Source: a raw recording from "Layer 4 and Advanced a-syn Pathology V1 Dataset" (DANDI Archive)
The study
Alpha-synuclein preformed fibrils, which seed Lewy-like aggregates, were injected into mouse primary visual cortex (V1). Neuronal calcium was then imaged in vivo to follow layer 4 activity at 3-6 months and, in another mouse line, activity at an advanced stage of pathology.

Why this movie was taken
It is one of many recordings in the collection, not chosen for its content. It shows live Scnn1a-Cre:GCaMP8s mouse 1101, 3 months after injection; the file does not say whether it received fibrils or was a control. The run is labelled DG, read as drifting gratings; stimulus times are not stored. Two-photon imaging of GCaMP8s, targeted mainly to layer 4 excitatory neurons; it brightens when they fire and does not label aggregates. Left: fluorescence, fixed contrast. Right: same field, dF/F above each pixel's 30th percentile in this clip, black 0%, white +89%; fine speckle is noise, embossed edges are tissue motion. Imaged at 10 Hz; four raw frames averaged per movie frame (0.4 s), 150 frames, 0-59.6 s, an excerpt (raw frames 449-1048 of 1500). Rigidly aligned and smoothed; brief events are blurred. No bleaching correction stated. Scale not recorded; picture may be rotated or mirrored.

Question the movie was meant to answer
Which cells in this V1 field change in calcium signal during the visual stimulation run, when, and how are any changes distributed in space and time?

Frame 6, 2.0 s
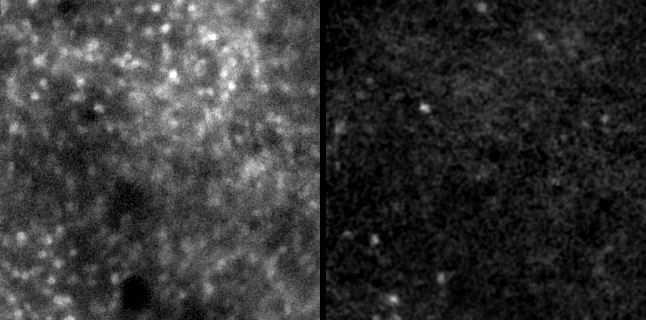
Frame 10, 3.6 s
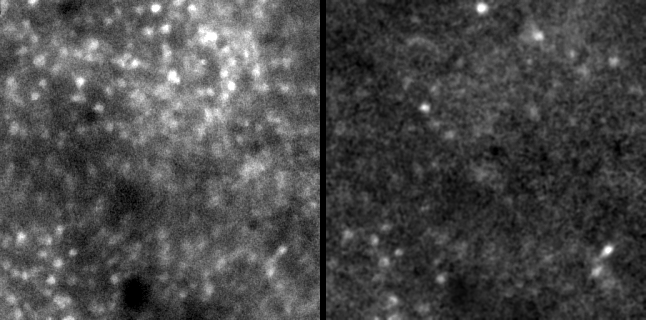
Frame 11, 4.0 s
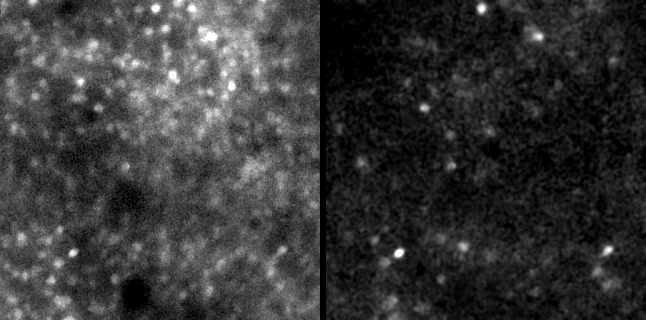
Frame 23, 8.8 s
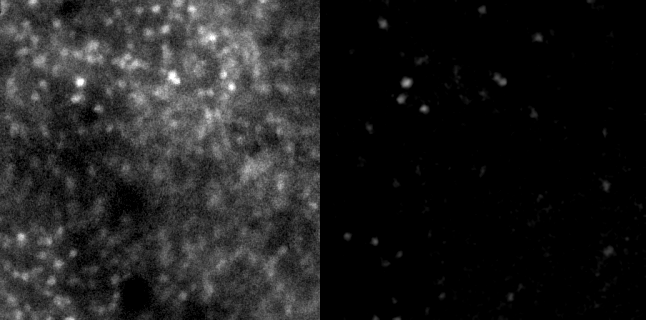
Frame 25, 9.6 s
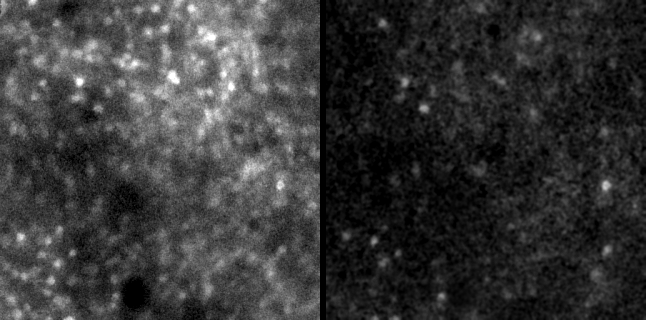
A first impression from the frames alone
The diffuse signal can fall in one frame after a slower climb, the reverse of usual indicator kinetics. Seen: after the 2.4 s dip the haze climbs over about 1.2 s to 3.6 s, then drops nearly field-wide by 4.0 s. At 39.2 s another drop of about 14% takes one frame, without a matching jump in cell position. Known: GCaMP usually rises faster than it decays, because calcium must unbind and be cleared. Inference: synchronous neuropil activity, which the notes favour, does not easily explain abrupt falls. Part of the diffuse signal may be a change in excitation, collection or blood absorption. Synchronous inhibition or stimulus offset ending a broad drive also remains possible. Which of these holds decides how far every field-wide event can be read as physiology.

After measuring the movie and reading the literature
Background glow drops abruptly but rises just as fast
The background glow in this mouse visual cortex does drop by about 9-14% in 0.4 s at the two named moments, but over the minute it rises just as abruptly; part of it follows a 4-second cycle seen in the visual-stimulus runs, while the cause of the two named drops remains untested.

What could not be tested comes first: stimulus times, unaveraged 10 Hz frames, laser power and a calcium-insensitive marker are all missing, so the cause of any single fall is inferred.

The first reader saw the diffuse glow of a V1 field climb over about a second and drop within one 0.4 s frame. Both named falls are real: 9.3% at 4.0 s and 14.0% at 39.2 s, in 64 of 64 blocks, without unusual change in tissue structure.

They do not represent a general rule. Of 149 steps, 19 falls and 18 rises exceed 8%, and step skew is indistinguishable from a symmetric surrogate. The same measure finds the expected fast-rise shape in 69 of 76 cells. So the glow lacks the cells' usual asymmetry, which supports part of the reader's concern, but the asymmetry is not reversed. One result goes against this: after the mean 4 s cycle is removed, falls become more abrupt than rises in this movie (skew -0.67, p=0.0006). That rests largely on three steps and appears in none of five other movies.

The glow carries a 4 s cycle in 5 of 5 grating clips, at similar phase of the absolute frame count in four mice (p about 0.03 with one clip per mouse). With the window chosen from other mice, the glow falls in 15, 13, 13, 13 and 12 of 15 cycles, against 7 of 15 in the one spontaneous run. I infer a repeating stimulus. The evidence is moderate: the spontaneous run gives 11 of 15 at its own best offset, and cells lock in only two of five clips.

The cycle does not explain the named falls, which remain -9.1 and -14.6% without it, and it accounts for 28% of this movie's variance. The fall at 39.2 s ends a bright five-second epoch with reduced structural match, perhaps movement or arousal.

Reproducible spatial structure beyond a common factor speaks against pure laser or detector change. The haze-cell correlation (0.82) does not, because gain would produce it too. Haemodynamic and axial contributions stay open; the vessel lumen is clipped. Summed activity with spread timing would be less asymmetric than single cells (simulation), and jGCaMP8s half-decay is near 0.2 s in flies, so a 0.4 s fall is not prohibited.

Coherent grating-driven V1 neuropil is published (PMC5519560), as is strong neuropil with jGCaMP8 (PMC10060165). The source paper was not found. The finding is mostly ordinary, with an honest unknown about the two named falls.

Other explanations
1. Laser, gain or collection fluctuation (about 10% as main cause; a contribution remains open). For: fractional modulation 1.02 in the dimmest decile, 1.01 in the brightest; haze rises and falls symmetrically while cells do not. The haze-cell correlation of 0.82 does not discriminate, since gain would also scale cell contrast. Against: spatial residuals; cell contrast scales 0.68 as much as haze, although this depends on the assumed dark level (0.49-0.87 for +/-60 units).
2. Blood volume or absorption (about 10%). GFP controls show changes at gratings and locomotion, with about 1% quoted at locomotion (PMC12119086), smaller than the steps here. Untested.
3. Axial movement (about 10%, chiefly for 34-39 s): not excluded. Lateral motion: r=0.05 and -0.04 with haze, 0.04 step to step; under 3%.
4. Falls faster than the indicator: haze loses 37-92% of its excursion above its 2nd percentile in one frame; cells' median largest one-frame loss is 27%, and 4% of cells lose at least 50%. This favours the first reader, but floors differ (haze's inactive floor unknown; cells keep firing).
5. Synchronous inhibition versus loss of drive: not separable here.
Vessel lumen cannot arbitrate: 98.8% of its pixels are at the display floor.

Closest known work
Nearest: PMC5519560 (passages read): in mouse V1 layer 2/3, neuropil responds to gratings more strongly and reliably than cells and is coherent over at least 200 um. Same: field-wide haze partly tied to a likely grating cycle. Differs: OGB/GCaMP6s, layer 2/3, 0.5-0.6 s gratings; no fall-versus-rise analysis in the passages read. Left as new: only that haze here lacks the cells' fast-rise asymmetry, a small descriptive point.
PMC10060165 (passages read): jGCaMP8 in mouse V1; rapid rise and decay, strong neuropil; jGCaMP8s half-decay 198 +/- 21 ms in a fly visual preparation. Differs: viral, layer 2/3, no fibrils.
PMC12119086 (passages read): haemodynamic occlusion in two-photon GFP controls.
PMC8643497 (passages read): S1 of striatal fibril mice, GCaMP6s; transient kinetics unchanged.
PMC6971207, PMC7092962: not opened, abstract openings only.

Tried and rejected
Raw asymmetry by skew, run length and extremes: none, with a positive control in cells. Lateral motion as driver: rejected. Purely common multiplicative factor: rejected by spatial residuals. Vessel lumen as reference: clipped. Soma decay comparison: inconclusive. Circular choice of cycle window: re-chosen from other mice, same counts. The 4 s cycle as the cause of the named falls: rejected.
Could processing produce it? Four-frame averaging blurs real kinetics and can hide sub-0.4 s asymmetry, though cells stay asymmetric under the same averaging. The 60 s excerpt gives 15 cycles only. Alignment does not rescale brightness (inference). The right panel's per-pixel 30th-percentile zero exaggerates visible drops to black; I used the left panel. Row-wise timing inside a frame is averaged away; frame 99 has a row gradient, frames 9 and 115 column gradients.

